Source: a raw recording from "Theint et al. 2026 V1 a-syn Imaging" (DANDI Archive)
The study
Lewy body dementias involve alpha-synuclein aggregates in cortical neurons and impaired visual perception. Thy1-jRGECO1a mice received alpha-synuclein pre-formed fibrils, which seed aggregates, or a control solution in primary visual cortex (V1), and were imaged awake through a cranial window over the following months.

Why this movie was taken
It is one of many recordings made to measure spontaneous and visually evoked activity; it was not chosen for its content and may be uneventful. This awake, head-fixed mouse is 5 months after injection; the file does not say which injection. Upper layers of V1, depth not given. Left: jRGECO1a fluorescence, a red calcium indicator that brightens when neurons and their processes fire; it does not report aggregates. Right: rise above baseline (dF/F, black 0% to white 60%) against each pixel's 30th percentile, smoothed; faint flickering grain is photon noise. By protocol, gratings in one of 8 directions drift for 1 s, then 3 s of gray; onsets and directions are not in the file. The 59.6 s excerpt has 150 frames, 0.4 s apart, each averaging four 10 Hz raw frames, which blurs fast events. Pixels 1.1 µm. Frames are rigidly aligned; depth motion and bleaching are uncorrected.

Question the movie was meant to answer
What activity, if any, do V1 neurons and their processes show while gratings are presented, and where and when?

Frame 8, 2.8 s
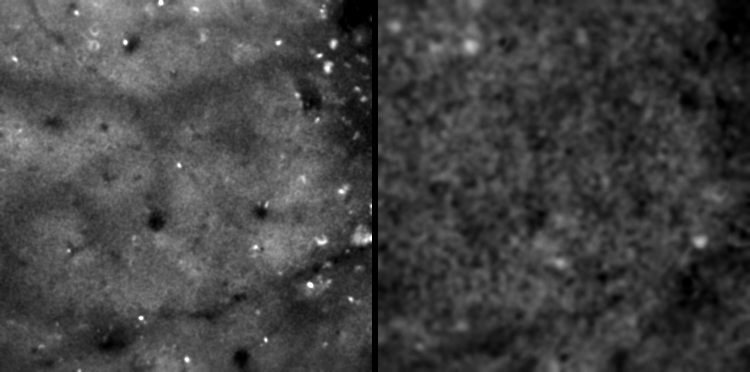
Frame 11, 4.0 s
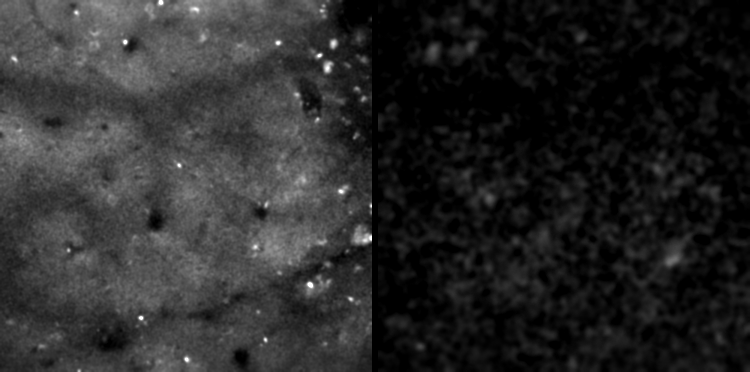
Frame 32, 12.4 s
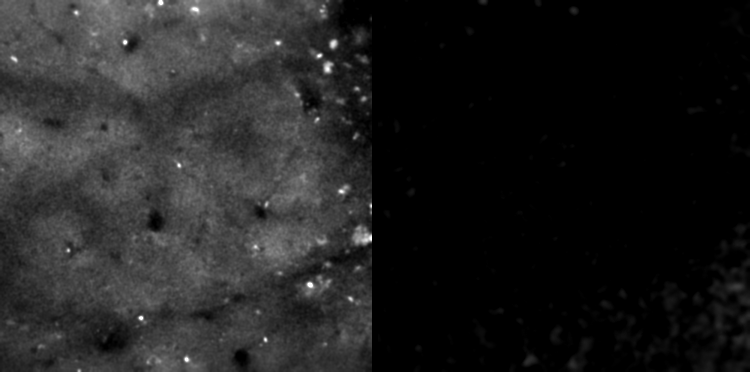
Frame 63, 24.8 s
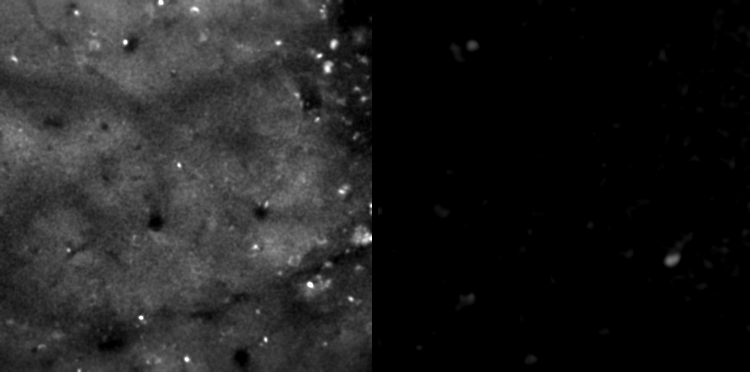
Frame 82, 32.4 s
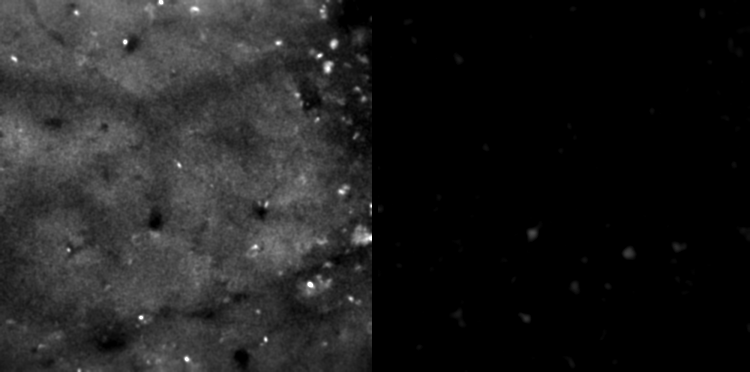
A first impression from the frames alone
One neuron brightens about every 4 s, mostly before the shared neuropil crest, with strength that waxes and wanes. Seen: the kymograph shows discrete bright episodes near 2.8, 5.8, 8.6, 10.6, 14, 18.4, 22, 26, 29.6-30.8, 34.8, 38, 42.4, 44.4, 46, 50.4, 54 and 57.4 s. Many last 1-2 s. Most come 1-2 s before the neuropil crest and fade as other cells rise. The order is not fixed: near 2.8, 34.8 and 46 s the soma rises with the neuropil. Episodes are weakest near 30 and 50 s and strong near 18.4, 38, 54 and 57.6 s. Inference: it could be a neuron suppressed by the grating and active in gray, an offset or anticipatory cell, or a cell that leads the population response. The variable strength could reflect grating direction or arousal.

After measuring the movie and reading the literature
A V1 neuron builds between gratings, then shuts off
One brain cell in the mouse's visual cortex brightened during most gaps between moving-stripe patterns and dimmed as the surrounding tissue responded, which fits a known class of cells silenced by visual stimuli, although the stimulus times had to be inferred.

What cannot be tested comes first: grating onsets and directions are missing, so the link between this cell and the stimulus rests on the tissue's own response.

The cell is real. It is a bright crescent beside the oblique vessel, and its brightening fills that body and nothing around it. It follows the 4 s stimulus clock: 46% of its variance sits at 0.25 Hz, beyond all 5000 shuffles. On average it is dim for about a second, climbs through the gap and falls. The fall between 2.8 and 3.6 s occurs in 15 of 15 cycles. The climb is less regular: late gap exceeds early gap in 13 of 15, but the final step rises in only 6, so the smooth ramp owes something to averaging.

As it falls the neuropil rises. Of 68 locked spots, 47 peak at least 1.2 s away from it and 11 share its phase. It is thus nearly opposite to the majority. Coming '1-2 s before the crest' does not show leading, because on a repeating clock that equals lagging by 2-3 s, and climb size does not predict the next response (rho 0.13, n=14).

Could processing have made it? Averaging four frames cannot create a 4 s rhythm, though it blurs the edges, and the dF/F baseline is one constant per pixel (inference). The fall is present in the raw fluorescence. Neighbouring bodies, sideways shift and dark pixels do not reproduce it. Depth motion is uncorrected, and one excerpt cannot show stability.

Elsewhere, the strict test finds 2 of 74 spots in another field of this mouse, one falling in 15 of 15 trials; 3 of 125 in a second mouse, where the tissue is also falling; 0 of 145 in a shallow recording; and none in two black-screen movies (0 of 84, 0 of 22). I claim one clear repeat. Other assumed onsets let more spots pass, so the test depends on the inferred onset.

The best reading is a neuron suppressed by gratings and active in gray (0.75). Suppression as the cause is untested. Offset, early-onset ON and anticipatory readings remain possible.

Such cells are published. PMC12094227 describes visual-cortex cells rising between images and inactivating at onset. PMC13496207 images ramp-up cells in awake mice and attributes the ramp to recovery, not prediction. The source preprint could not be opened. Nothing here concerns synuclein. What remains is one more example of a known kind.

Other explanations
1. Delayed offset or rebound cell, 0.09. For: active in gray. Against: with onset at 2.4-2.8 s, offset is near 3.4-3.8 s and the mean rise starts only at 0.8-1.2 s of the next cycle.
2. Ordinary ON cell with an earlier grating onset, the neuropil rise being late or an offset response, 0.06. For: onsets are not recorded; 11 other locked spots share the target's phase. Against: 47 of 68 locked spots peak far from it; in other6 neuropil and the strongest cell jump together.
3. Learned anticipation, 0.05. For: high just before the inferred onset on a fixed schedule. Against: the last step before the fall rises in only 6 of 15 cycles; published controls show such ramps with random intervals and in naive mice (PMC13496207). Not excluded here.
4. Cell that leads or drives the population, 0.02. On a 4 s clock, leading by 1-2 s equals lagging by 2-3 s; gap level does not predict the next response (rho 0.13, n=14, low power).
5. Motion, monitor light, subtraction or processing artefact, 0.03. The raw fall survives; neighbouring bodies and dark pixels differ; no lock before a black screen. Depth motion was not corrected.

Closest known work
PMC12094227 (opened), nearest: STIM-OFF clusters in mouse visual cortex; cluster 5 'gradually increased its activity during the ISI/omission interval, reaching its maximal firing rate at the stimulus onset before rapidly inactivating'. Same: time course of the averaged waveform. Differs: spikes, task-trained mice, natural images of 250 ms, short gaps.
PMC13496207 (opened): two-photon imaging of awake mice; stimulus-inhibited 'ramp-up' cells, including many excitatory and VIP cells, rising in gray for about 4 s after stimulus onset; shown to be recovery, not prediction; cites earlier reports of ramping cells in V1. Differs: areas PM and PPC, GCaMP8f, audio-visual 0.2 s static gratings.
PMC7591255 (not opened; abstract): V1 VIP cells suppressed by other directions and contrasts. Thy1 lines label mainly excitatory cells (established knowledge), so VIP identity is unlikely.
PMC7043888 (not opened; abstract): VIP dynamics change with familiarity.
PMC6098074 (opened): calretinin cells, surround suppression only; not a match.
Left as new: only one example in a Thy1-jRGECO1a mouse with 1 s gratings and 3 s gray; no new kind of behaviour.

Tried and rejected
Direction recovery from an eight-cycle repeat: lag-8 similarity 0.00, other lags -0.13 to 0.09; no tuning claim.
Gap level against previous/next population response and next neuropil: rho 0.31, 0.13, 0.32, none significant. Post-fall level against simultaneous ON response: rho -0.59, p 0.03 uncorrected among five tests, not relied on.
Lagged neuropil and ring regression cut the 0.25 Hz share from 43% of the raw trace to 21% of the residual, leaving 61% of variance. The regressors carry the same rhythm, so this over-corrects, but it does go against the size of the lock.
A raw-decrease map over all pixels gave 13 hits in other6 and 29 in other2, many on vessels or dim tissue; replaced by the stricter test of a check.
The locking threshold passes up to 6 active spots at the 0.18 Hz control frequency in a black-screen movie, 0 at 0.25 Hz.
Second main candidate (24,47) is strong only in the first half and is not claimed.

